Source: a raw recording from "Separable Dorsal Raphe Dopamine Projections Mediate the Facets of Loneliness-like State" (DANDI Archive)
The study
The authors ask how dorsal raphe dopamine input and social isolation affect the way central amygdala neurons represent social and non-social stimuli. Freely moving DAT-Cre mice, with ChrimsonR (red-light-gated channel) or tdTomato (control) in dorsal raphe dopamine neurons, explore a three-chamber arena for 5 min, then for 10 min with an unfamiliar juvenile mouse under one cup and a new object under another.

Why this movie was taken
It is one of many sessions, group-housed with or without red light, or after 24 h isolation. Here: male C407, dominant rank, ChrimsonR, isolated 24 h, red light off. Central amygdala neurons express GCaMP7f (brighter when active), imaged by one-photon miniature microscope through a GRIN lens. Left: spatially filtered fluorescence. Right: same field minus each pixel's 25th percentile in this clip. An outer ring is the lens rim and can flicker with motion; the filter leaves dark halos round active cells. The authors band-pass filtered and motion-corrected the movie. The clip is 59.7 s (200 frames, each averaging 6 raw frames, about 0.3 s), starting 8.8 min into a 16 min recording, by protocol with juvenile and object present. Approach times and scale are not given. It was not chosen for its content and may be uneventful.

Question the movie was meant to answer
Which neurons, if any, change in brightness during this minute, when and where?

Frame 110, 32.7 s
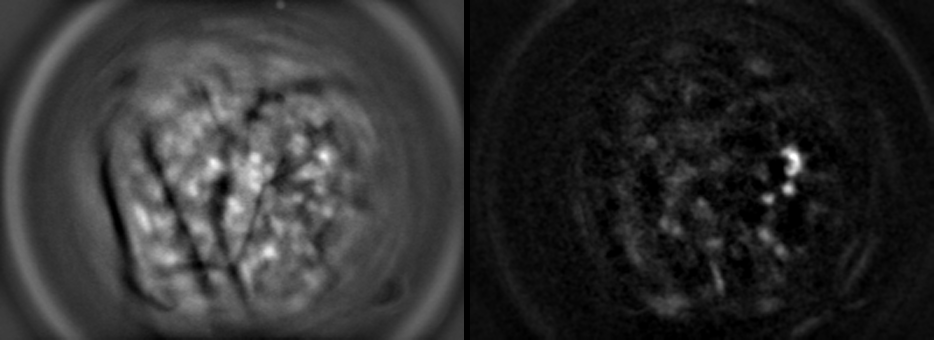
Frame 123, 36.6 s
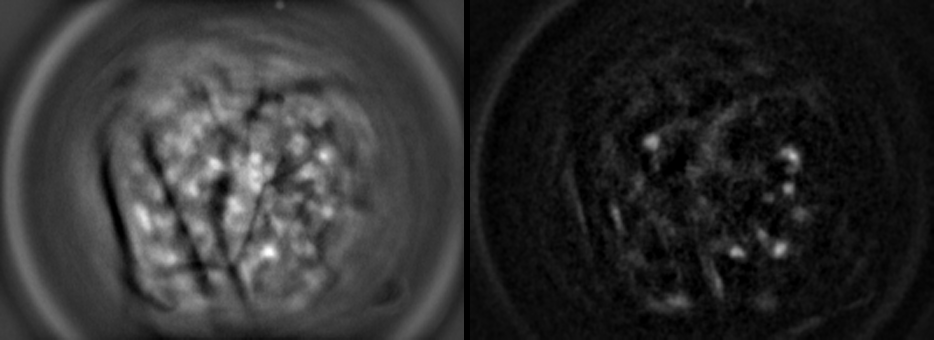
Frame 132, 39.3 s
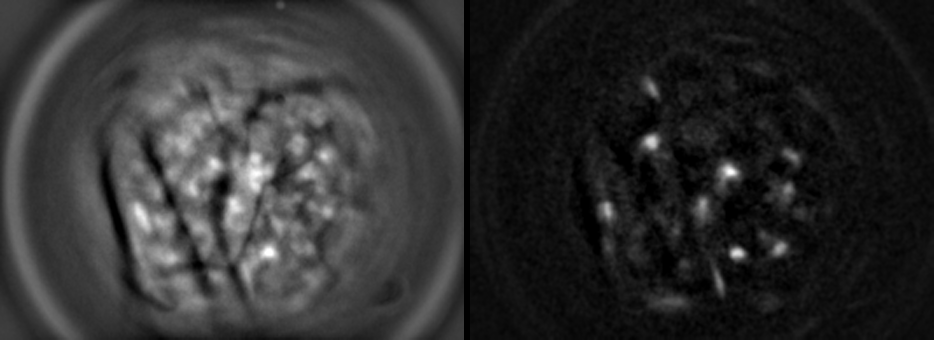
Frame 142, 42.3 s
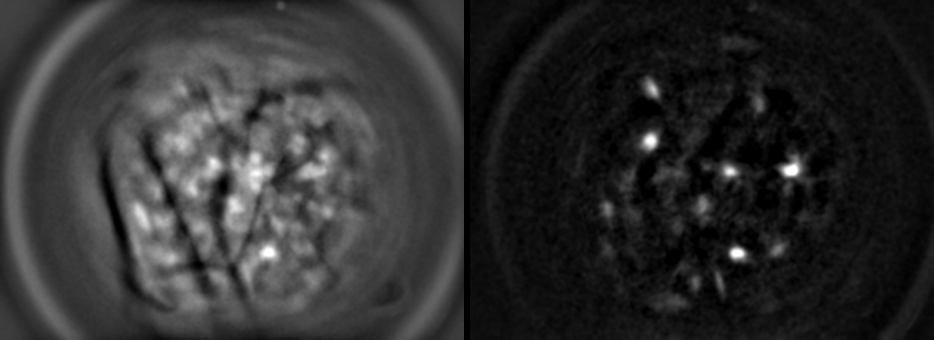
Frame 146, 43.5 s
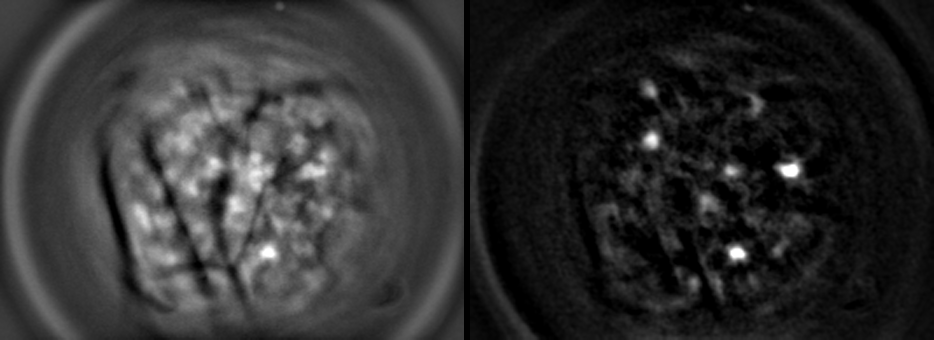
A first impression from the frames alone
Two widely separated neurons share one slow bout of about 25 s. Seen: the notes single out the junction-side cell as uniquely persistent, but the upper oblique-vessel neuron has nearly the same lifetime. It is faint by 32.4-33.9 s, clear at 35.7 s, brightest near 42 s, and still weakly lit at 59.7 s. The junction-side cell is faint at 33.9 s, peaks near 46 s and is also still lit at the end. Known: GCaMP7f fades within a second or two of silence, so both probably kept spiking. Inference: cells too far apart for scattered light to link may have entered the same slow state, such as arousal, sustained input or neuromodulation, while other cells had shorter bouts. The peaks differ by about 4 s, so any shared drive would be shaped by each cell. One event in one minute could be coincidence.

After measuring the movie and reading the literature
Two distant amygdala cells: slow glows likely coincide
Two well-separated central amygdala neurons really did brighten slowly at nearly the same time, but equally well-matched distant pairs turn up in most one-minute clips by chance, and these two cells did not move together in two other recordings of the same mouse.

The test that would decide a shared state, slow correlation over the whole recording aligned to behaviour, could not be run; the clip is 60 s with no behaviour. Tests that could be run went mostly against it.

What is seen: in 2 of 51 cells, one event each, the reader is right. The upper cell starts near 30-32 s and peaks at 42.6 s; the junction-side cell starts about 1.7 s later and peaks at 45.3 s. Each stays above half peak for 17-19 s (14-16.5 s without background subtraction), against a median of 6 s, and both are still lit at the end. They are the longest bouts, but two other cells come close. Motion is at most 0.1 px, background is flat or opposite, and off-cell sites show nothing comparable. Frame averaging blurs only 0.3 s. The junction cell is clipped by the display, but its flanks keep the same course.

One premise fails. Light here does not fade in a second or two: 25 of 32 fast-rising events decay with time constants of 4-10 s. Part of the glow is therefore slow clearance. Still, an 8 s ramp, and in the upper cell a decay of 17 s against 5 s on an earlier occasion, point to at least 10-15 s of activity. That is inference, and the late part depends on the assumed decay.

The shared state is untested as a cause and unsupported as a pattern. The pair's r of 0.94 ranks third of 990; 54% of independent shuffles hold a distant pair as alike, and 5 of 6 movies do. Shifting this pair alone gives 6.5-9%. The upper cell's bout near 10 s has no partner, and the cells diverge from 43 s. In 0 of 2 other sessions of this mouse do the sites covary, though an artefact weakens one test and both were group-housed, so an isolation-specific link stays open.

Against my reading: the onsets are close, which only 6% of event pairs match, and the ramps are alike, in a period of more rising cells. Yet the two longest bouts also start within 2 s in 1 of the 5 other movies. I put a shared drive at 20%.

The nearest paper opened, PMC11499253, shows persistent, ramping social activity in hypothalamus. The source paper, in passages read, reports neither bout durations nor pairs. What is left is an example of two slow central amygdala bouts.

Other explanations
1. Shared slow state or input (arousal, neuromodulation, social contact), the reader's proposal: about 20%, untested. For: close onset, like ramps, and more cells rising at once at 27-45 s (5-10) than before (2-6). Against: J lags 1.7 s, the falls diverge from 43 s, U's early bout is unshared, no link in two other sessions. More activity across the field would also raise chance overlap.
2. Slow indicator or calcium clearance after a brief burst: about 4% as the whole explanation, though it contributes; the reader's 'fades within a second or two' does not hold here. Against: it gives no 8 s ramp, and 31 of 32 fast-rising events decayed with tau under 15 s.
3. Focus drift, motion, bleaching or shared background: under 1%. Shift at most 0.1 px, background flat or opposite, compact spots; the course survives without background subtraction.
4. Scattered light or filter crosstalk: under 1%. 141 px apart, nothing like it off-cell.
5. Processing: averaging 6 raw frames blurs by 0.3 s and cannot make a 17 s bout; the 25th-percentile subtraction affects the right panel, while traces come from the left with a constant offset; display clipping alters J's core only. The 60 s excerpt cannot create the bouts but does inflate correlations between single broad events.

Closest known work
Nearest: PMC11499253 (opened, passages): ramping and persistent single-cell calcium activity in mouse VMHvl during mating; 30% of cells had autocorrelation half-width over 25 s; shared low-dimensional slow dynamics; cells peak at different times. Same: slow subcortical activity in a social setting. Differs: hypothalamus, females, behaviour-aligned, 15 mice. Left as new here: only an example of slow bouts in two central amygdala cells.
PMC12316461 (opened, passages): same data; tests responses to cups, not long bouts or cell pairs.
PMC8202083 (opened, passages): cross-correlation of central amygdala and raphe ROIs in freely moving GCaMP6 mice during pain. Same: asks about synchrony within the region. Differs: lens-less imaging, three ROIs per region, sub-second lags.
PMC10060165 (opened, passages): jGCaMP7f half-decay 0.28 s after a visual stimulus in one preparation, far faster than decays seen here.
PMC6703899 (abstract opening only): central amygdala GABA neurons imaged in cataplexy.

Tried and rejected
Motion, focus drift, shared background, scattered light: rejected. Display clipping: present in J, checked with flank pixels. Late decay constants in a check had a rounding error and some onset fits there failed for other cells; decays were redone in checks, and only the J and U onsets are used. The 16 min shuffle and behaviour alignment could not be run. Nine literature searches found no report of paired slow bouts in central amygdala.

